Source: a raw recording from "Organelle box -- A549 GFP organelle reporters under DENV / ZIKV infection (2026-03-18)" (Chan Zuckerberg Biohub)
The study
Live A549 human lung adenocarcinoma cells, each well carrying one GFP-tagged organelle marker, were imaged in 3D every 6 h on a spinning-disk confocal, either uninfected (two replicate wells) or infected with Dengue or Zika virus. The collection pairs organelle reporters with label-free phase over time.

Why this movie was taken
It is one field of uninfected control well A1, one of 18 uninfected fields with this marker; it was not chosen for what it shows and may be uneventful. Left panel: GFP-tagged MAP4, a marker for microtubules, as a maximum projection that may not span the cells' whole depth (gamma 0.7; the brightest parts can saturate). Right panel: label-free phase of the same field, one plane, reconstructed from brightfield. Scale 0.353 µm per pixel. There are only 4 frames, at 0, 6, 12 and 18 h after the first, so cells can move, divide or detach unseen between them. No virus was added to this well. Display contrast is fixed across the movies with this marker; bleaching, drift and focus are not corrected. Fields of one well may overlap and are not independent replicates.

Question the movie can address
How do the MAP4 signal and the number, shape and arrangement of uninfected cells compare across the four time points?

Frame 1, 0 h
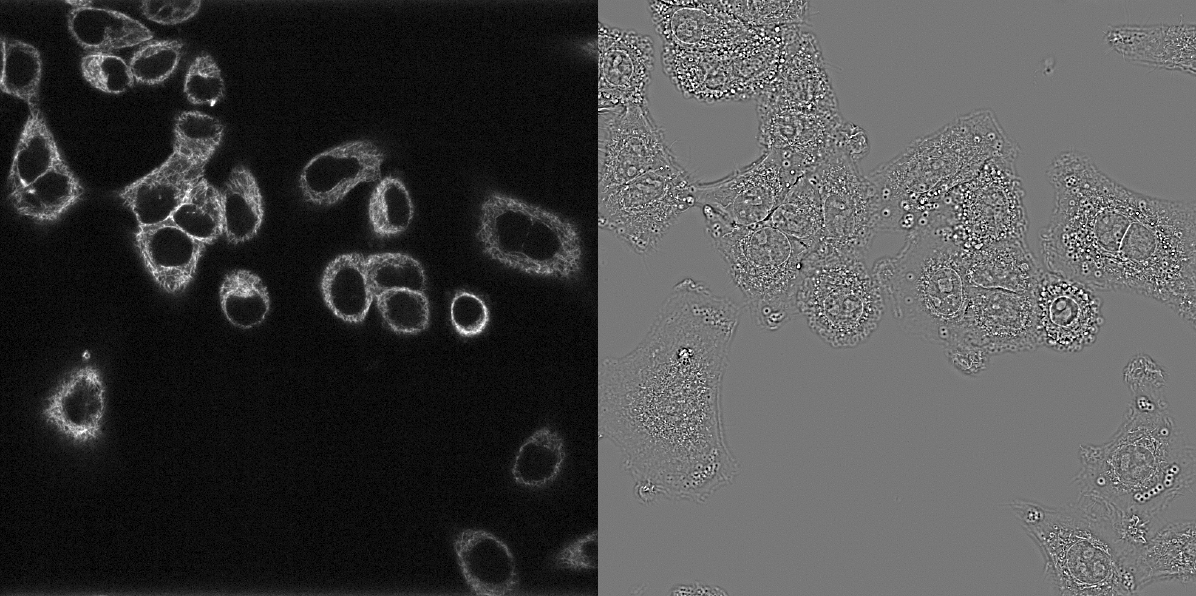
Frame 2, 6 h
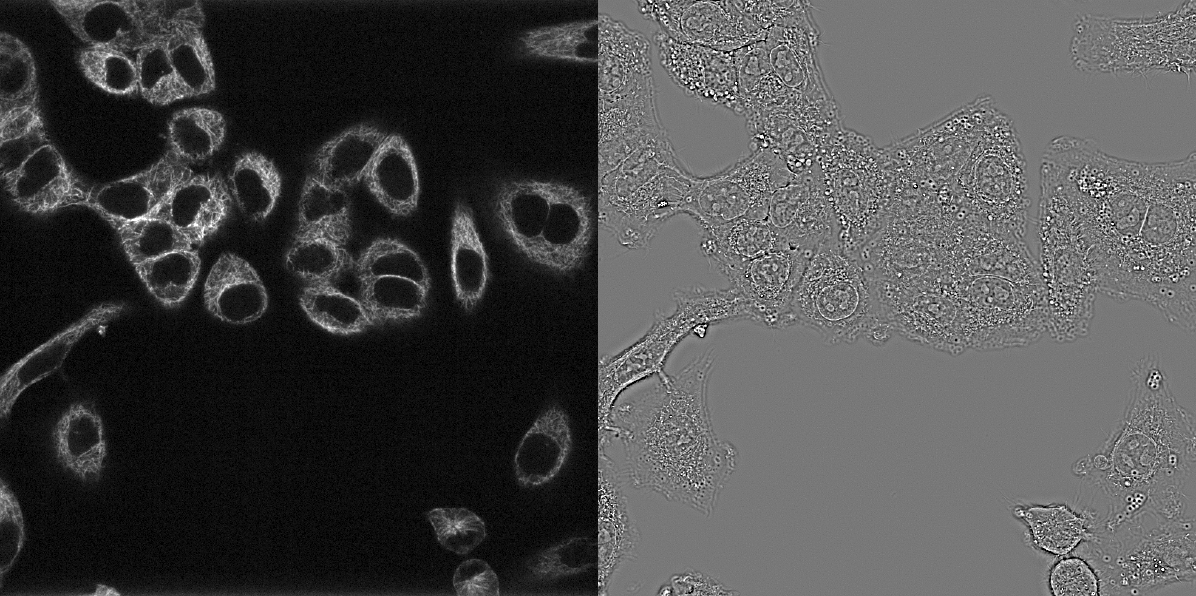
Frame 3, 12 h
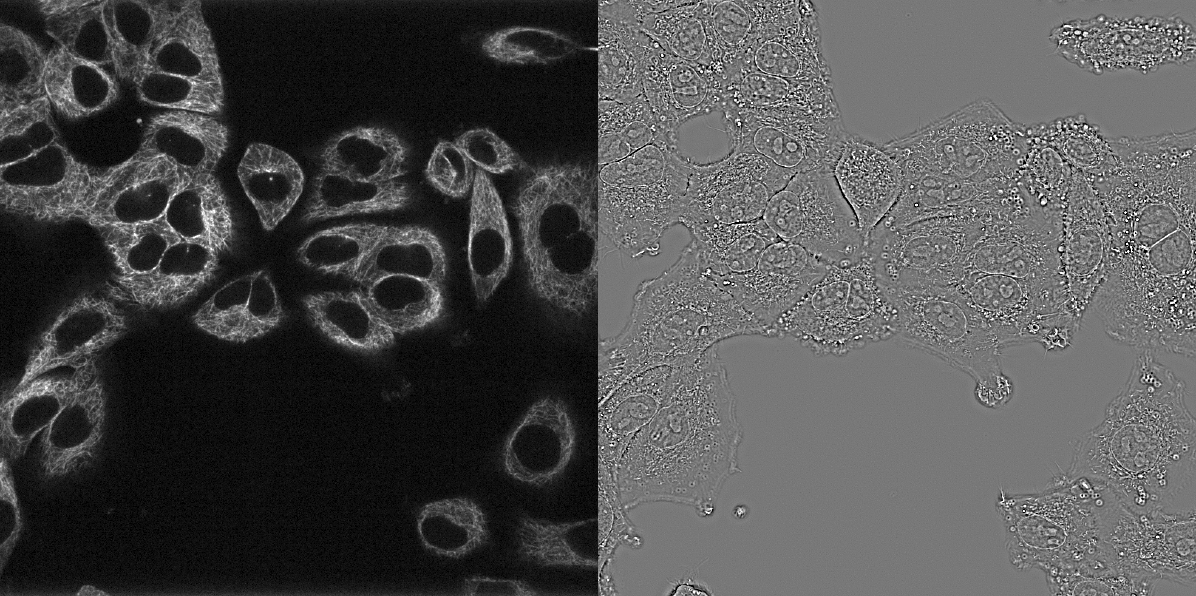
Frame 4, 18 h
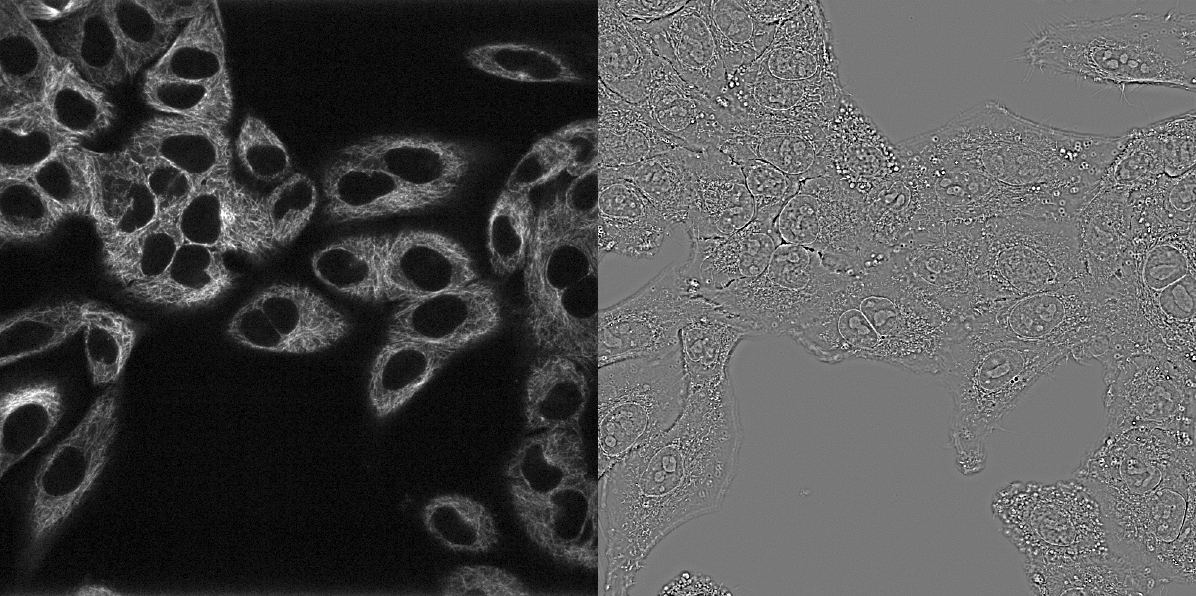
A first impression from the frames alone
One nucleus becomes two in an uninfected cell, with a MAP4 strand between them and one shared array. This cell has a single rounded nucleus at 0 and 6 h. At 12 h it holds two abutting nuclei, split by a thin MAP4 strand, above one continuous network, and at 18 h the two nuclei and thin strand are still there. Phase shows a sharp line only between the nuclei, with no border crossing the cytoplasm. Mitosis with failed or regressed cytokinesis is the likeliest cause. Appearing within one 6 h gap in a well without virus, it sets a baseline rate to know before calling multinucleation a viral effect. Alternatives are sisters that are still tightly pressed, or one nucleus cleft by a microtubule bundle.

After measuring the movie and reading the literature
One nucleus becomes two in a virus-free cell
In one lung cancer cell outline that received no virus, a single nucleus was replaced within six hours by two touching nuclei that were still together six hours later, probably because the cell did not finish dividing, although two daughter cells pressed tightly together are not ruled out.

What could not be tested comes first. No frame shows the division, no membrane or DNA marker is available, and the only substitute, a search for a border across the cytoplasm, gave opposite answers in the two channels. Everything below concerns one cell in one field.

A cell at the free lower edge of the central group has one rounded nucleus at 0 and 6 h and two abutting nuclei, with separate nucleoli, at 12 and 18 h. Both channels agree, so projection did not create the two nuclei. Identity across the gap is inferred from position and neighbours. Nuclear area goes from 155 µm² to 85 + 96 and then 138 + 121. The first rise is only 17%, and the second may be flattening.

The strand between the nuclei does not simply persist. Relative to cytoplasm it falls from 1.03 to 0.11. A second cell, paired in all four frames, reads 0.06-0.15. Pairs elsewhere read 0.74-4.7 in 14 readings, with one more at 0.52, but only two of those pairs were seen to separate. The fall could be real loss of a microtubule bundle or border, or the strand leaving the projected slab as the cell spreads.

At 12 h this cell cannot be told from new sisters. At 18 h one outline, a phase bar limited to the nuclear interface and the faint strand favour a binucleate. The phase test finds no dark border; the MAP4 test gives values on the border side for all three target paths, perhaps because these end at the dim cell edge. I therefore put mitosis with failed or regressed cytokinesis at about 60%, pressed sisters at 27%, a cleft nucleus at 8%, and fusion or mistaken identity at 5%. The first reader's 'one shared array' is unproven.

In five other movies no case of one nucleus becoming two with a faded strand was recognised, in a search that was not exhaustive. One cell in uninfected1_6 and one in ZIKV_2 changed from one nucleus to two within one outline and remain unresolved. One event without a denominator sets no baseline rate; it only cautions that binucleate-looking cells occur in a well without virus.

No paper accompanies the record. The nearest paper opened, PMC5355243, reports binucleation in 0.92% and 7.19% of divisions of untreated HBEC and MeT5A cells; PMC11090133 shows late furrow regression in hepatocyte organoids. What is left as new is one example with this marker and an untested idea that strand brightness could help scoring. The predicted membrane channel is the next check.

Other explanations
1) Completed division, sisters tightly pressed, about 27%. For: two pairs in uninfected2_5 that looked joined separated 6-12 h later; 12 h strand in the pair range; MAP4 dark-path result. Against: strand faded rather than thickened; no dark phase border.
2) One nucleus cleft by a microtubule bundle, about 8%. For: notched nuclei are common here; published microtubule-driven nuclear deformation (PMC13672370); small area rise 6 to 12 h. Against: full-width phase bar remains when the strand is nearly gone.
3) Fusion with a neighbour or wrong identity over the 6 h gap, about 5%. Against: same edge position and neighbours.
4) Artefact making the two nuclei: negligible, since phase and MAP4 agree at two times. Artefact making the strand fade: quite possible. The maximum projection may not span the cell, phase is a single plane, and the cell flattens (564 to 775 µm²), so a strand or border could leave the projected slab; the strand is only about 2.5 pixels wide in a downsized 8-bit movie.

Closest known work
Nearest: PMC5355243 (opened). Live imaging; untreated mononucleated cells gave binucleates in 0.92% of divisions (bronchial HBEC) and 7.19% (mesothelial MeT5A); regression of the cytoplasmic bridge is described in its chrysotile-treated cells. Same: binucleation without treatment in cultured human cells. Differs: cell lines, division seen directly, no MAP4.
PMC11090133 (opened): human hepatocyte organoids, tubulin and E-cadherin markers, 5-8% of M phases give a binucleate by late furrow regression. Differs: hepatocyte programme.
PMC4891019 (opened): chrysotile-treated RPE-1 and LC-HK2 daughters re-fuse 3-7 h after division. Differs: treated.
PMC11755469 (opened): neighbouring mononucleate cells mistaken for binucleates, the same pitfall as here.
PMC13672370 (opened): cytokinesis failure gives binucleate cells, mitotic slippage one deformed nucleus, induced in RPE-1.
Left as new: only a single MAP4 example in A549, plus an untested idea about strand brightness. No untreated A549 rate was found (searches 15, 16, 22, 29, 35).

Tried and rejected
Single-threshold areas merged the two nuclei at 18 h; replaced by seeded watershed. The 87-candidate hole search included gaps and notched nuclei, so no rate is claimed. One uninfected2_4 reading used swapped coordinates (0.17) and is discarded; corrected value 0.52. My first version said that the MAP4 border test failed its controls; in fact its few controls separate narrowly and the target falls on the border side, so it is now counted against. My first version also called all comparison pairs ordinary; the uninfected1_6 pair among them may itself be a new binucleate. Integrated GFP cannot tell one undivided cell from two attached daughters.

